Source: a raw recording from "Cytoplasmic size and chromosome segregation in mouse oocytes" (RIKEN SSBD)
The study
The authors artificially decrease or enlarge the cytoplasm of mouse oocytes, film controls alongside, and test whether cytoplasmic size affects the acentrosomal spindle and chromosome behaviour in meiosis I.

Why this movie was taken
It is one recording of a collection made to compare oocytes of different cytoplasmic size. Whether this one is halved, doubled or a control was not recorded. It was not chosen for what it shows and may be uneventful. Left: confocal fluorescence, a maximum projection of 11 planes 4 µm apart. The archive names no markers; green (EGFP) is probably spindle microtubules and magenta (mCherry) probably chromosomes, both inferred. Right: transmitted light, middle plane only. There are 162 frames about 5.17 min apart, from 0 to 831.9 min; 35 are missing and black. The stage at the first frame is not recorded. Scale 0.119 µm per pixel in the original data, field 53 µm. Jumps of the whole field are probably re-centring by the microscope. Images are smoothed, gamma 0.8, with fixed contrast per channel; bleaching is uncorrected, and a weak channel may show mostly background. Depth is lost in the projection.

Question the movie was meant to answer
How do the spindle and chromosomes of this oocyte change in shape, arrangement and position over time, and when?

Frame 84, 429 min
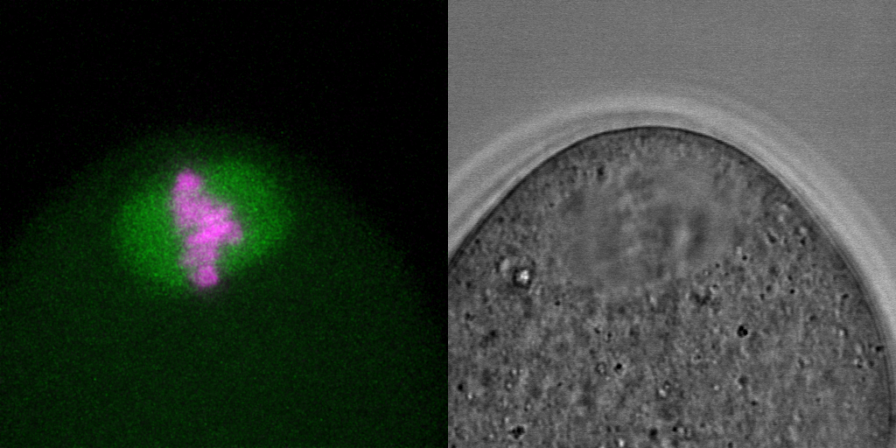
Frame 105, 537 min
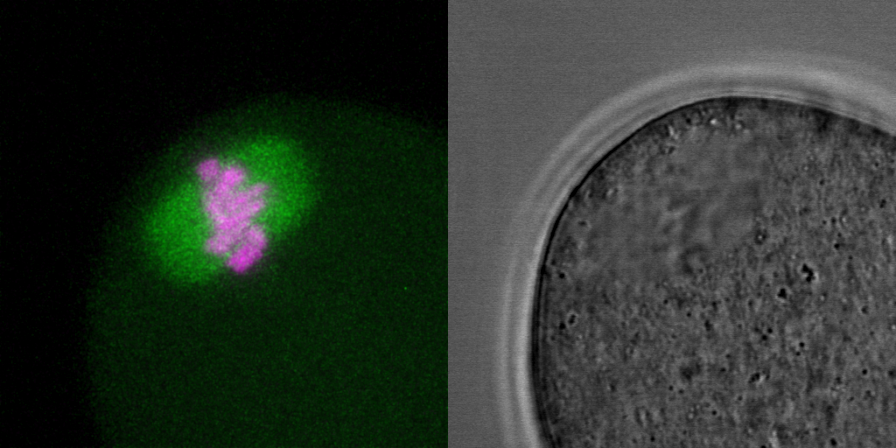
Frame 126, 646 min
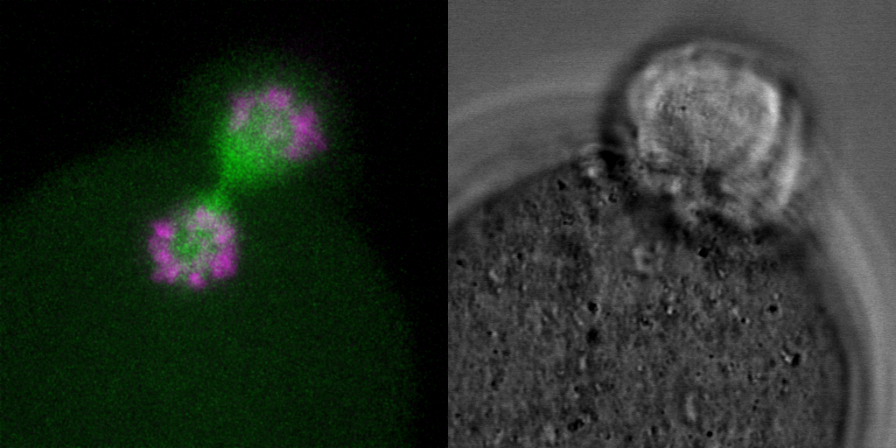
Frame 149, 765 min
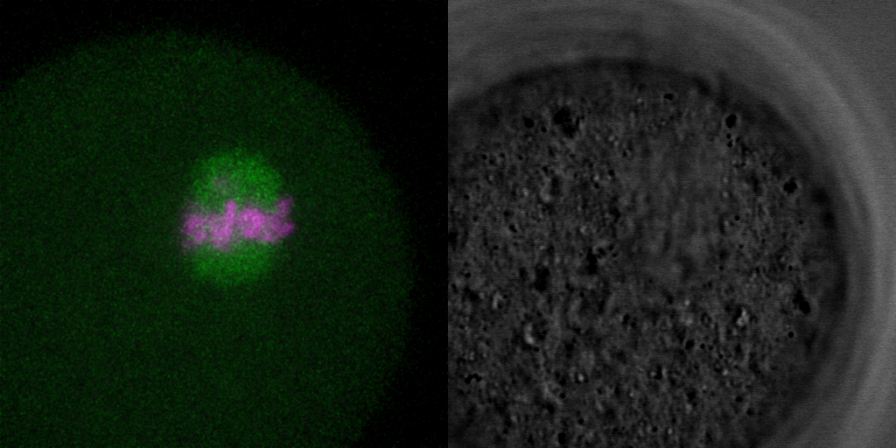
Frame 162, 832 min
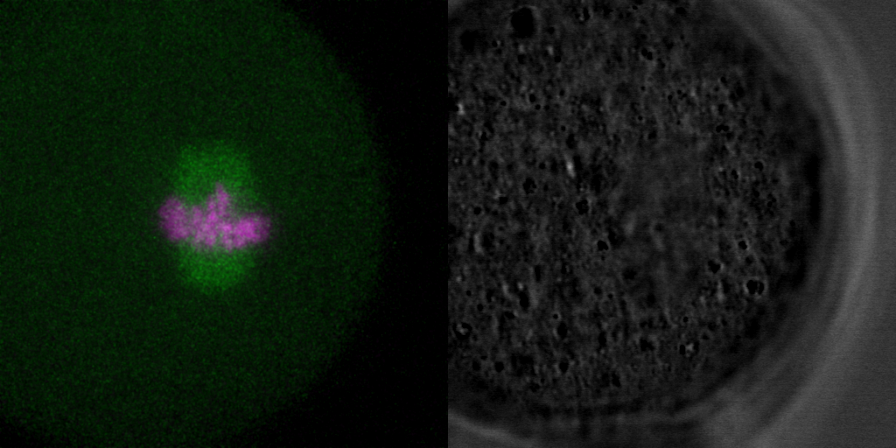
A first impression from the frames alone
Anaphase chromosome sets curl toward the midzone, then close into rings around microtubules. Seen: by 615 min both sets are crescents whose tips point toward the midzone. By 641 min they are nearly closed rings holding weak microtubule signal, with the bright midzone bundle entering at the mouth. The egg's ring interior is much brighter by 661 min. Established: in many centrosomal anaphases the sets instead curve around the focused pole. Inference: with broad poles losing microtubules, chromosomes may wrap the ends of the midzone bundle, so the meiosis II spindle may be seeded from its midzone side inside a chromosome cup and not rebuilt from the old pole. Cytokinetic compression or tilted discs could also give rings.

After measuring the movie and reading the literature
Chromosomes gather around leftover fibres between two egg divisions
After the first egg division, each chromosome set bowed at some point toward the fibres left between the sets (four of four eggs), and in one of the four the retained set then looked like a ring around those fibres as they drew in; whether the old fibres build the next spindle was not tested.

What cannot be tested comes first: no marker separates old from new microtubules, and only maximum projections of planes 4 um apart exist. Whether the first spindle's midzone seeds the second, and whether the ring is a true annulus, are therefore open.

Seen in this oocyte: the egg set is flat at 568-574 min and by 620 min is a bow 9.8 um wide and 2 um deep with tips toward the midzone. Both sets were slightly bowed at 563 min, so the change is not monotonic. At 641-661 min the egg set looks like a ring; its centre falls to 20% of rim intensity at 656 min, from 100% at 620 min. The polar-body set stays a cup. The chromosome channel is unsaturated there. Black frames hide the change from crescent to ring.

Before the ring, the old pole side of the egg set holds no signal above cytoplasm while the midzone side is bright. The egg half of the bundle then moves onto the chromosomes, from 6.8 um away to zero in about 41 min. Its summed signal dips 14%, never disappears, and rises 40% after the bridge is lost, against 8% on the polar-body side. The spindle is elongated in plane by 672 min.

Counts over four oocytes: bowing toward the midzone at some point, 4 of 4, but not sustained in two; empty pole side before convergence, 4 of 4; convergence followed by growth, 2 of the 2 measurable (main, and L18 with a prior 24% fall); measured hollow ring, 1 of 4. L26 shows a filled disc, what tilt alone would give, and its egg-half signal falls.

Projection could produce part of this. Tilt turns a bow into a face view, an end-on band looks like a closed ring, and rotation can brighten the core. A flat disc should stay filled, and a cup should show its floor unless that floor falls between planes. I put a true annulus at 60%.

My reading is that chromosomes and midzone remnant come together and meiosis II assembly begins there, with chromosomes as a band, as in the known meiosis I belt. The dip before the rise fits chromatin-driven new assembly at least as well as reuse of old polymer. The nearest paper, PMC6680117, found no ring at prometaphase II in six oocytes tracked in 3D; one projected ring at the edge of that stage does not overturn it. The source abstract does not mention this, and its full text was not reachable.

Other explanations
1. De novo assembly at the chromosomes on meiosis II entry; old midzone irrelevant. For: egg-half signal falls before it rises (14%, 24%) and rises after the bridge is gone; chromatin RanGTP nucleation is established (stated in PMC7253481). Against: no microtubule-free gap, and the cup fills from the midzone side. About 65% as the main source; compatible with the shapes seen.

2. Tilted flat disc, no wrapping. For: the egg set goes from side view to face view; L26 goes from crescent (f116) to filled disc (f118-121), as tilt alone predicts. Against: the main ring core/rim of 0.20 versus 0.88-0.99 in the L26 disc. Tilt contributes; tilt alone about 20%.

3. Cup or shell whose floor is dimmed by the 4 um plane spacing or lies between planes. For: the side view at f120-122 is a bow with a bright floor, so an en-face view should be filled unless the floor opens or is missed. Against: the hole persists over five consecutive frames. About 20%.

4. Cytokinetic compression. For: neck narrows over the same minutes. Against: bowing lies more than 8 um from the neck, and the polar-body set is bowed at f110-112 before strong constriction. About 10%.

5. Passive drag on a broad spindle, leading centromeres and lagging outer chromosomes. Fits the early bow (both sets +0.03 at f110). Against, for the late egg bow: it grows while set separation is steady at 22-24 um (f115-121). Not excluded.

6. Saturation or overlay: excluded for the ring.

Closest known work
Nearest: PMC6680117 (opened). 3D tracking from anaphase I to metaphase II in mouse oocytes. Same: stages; about 40 min to interkinesis, about 40 min interkinesis. Our ring, about 80-105 min after anaphase onset, falls at their interkinesis/prometaphase II boundary. Differs: in 6 tracked oocytes it reports no equatorial ring/belt at prometaphase II, and it does not follow midzone microtubules live. Left as new: one projected ring in one oocyte, and the live approach of the half-midzone to the chromosomes in two. One projected case does not overturn a 3D result.

PMC7253481 (passages opened): same laboratory, EGFP-Map4 and H2B-mCherry; bipolar meiosis II spindle within 0.1 h of meiosis II entry; Prc1 on the anaphase midzone and central metaphase II spindle. No midzone-seeding statement in the passages read.

PMC12457643 (passages opened): meiosis I prometaphase belt around a spherical spindle. Same geometry, different stage.

PMC6168559 (passages opened): anaphase I timing and midzone narrowing; set curvature not mentioned in the passages returned.

PMC3179692 (passages opened): midzone-induced furrowing at the second polar body; different question.

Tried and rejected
First neck finder placed the furrow near the crescents and gave false splits at f110-122; replaced by the narrowest-width neck. The axial profiles and pole-side zeros of a check do not depend on the neck. Automatic ring measure fails at f131-132, where blobs merge. L41 and L26 green sums are unreliable: L41 neck placement fails at f125-128 and the polar body overlaps later; L26 is tilted and f123 returns a displaced centroid (+2.9 um). L41 f141 looks ring-like by eye, but core/rim is 0.96 with the polar body overlapping, so it is not counted. L18 f139-140 of a check locked onto a neighbouring cell and are not used. Projection: a maximum projection is not total polymer; rotation of the microtubule mass toward the viewer could raise core brightness and part of the measured growth, and could make an end-on band look like a closed ring. The rise in the main oocyte (+40%) exceeds the polar-body side (+8%), which argues against a general focus change only.

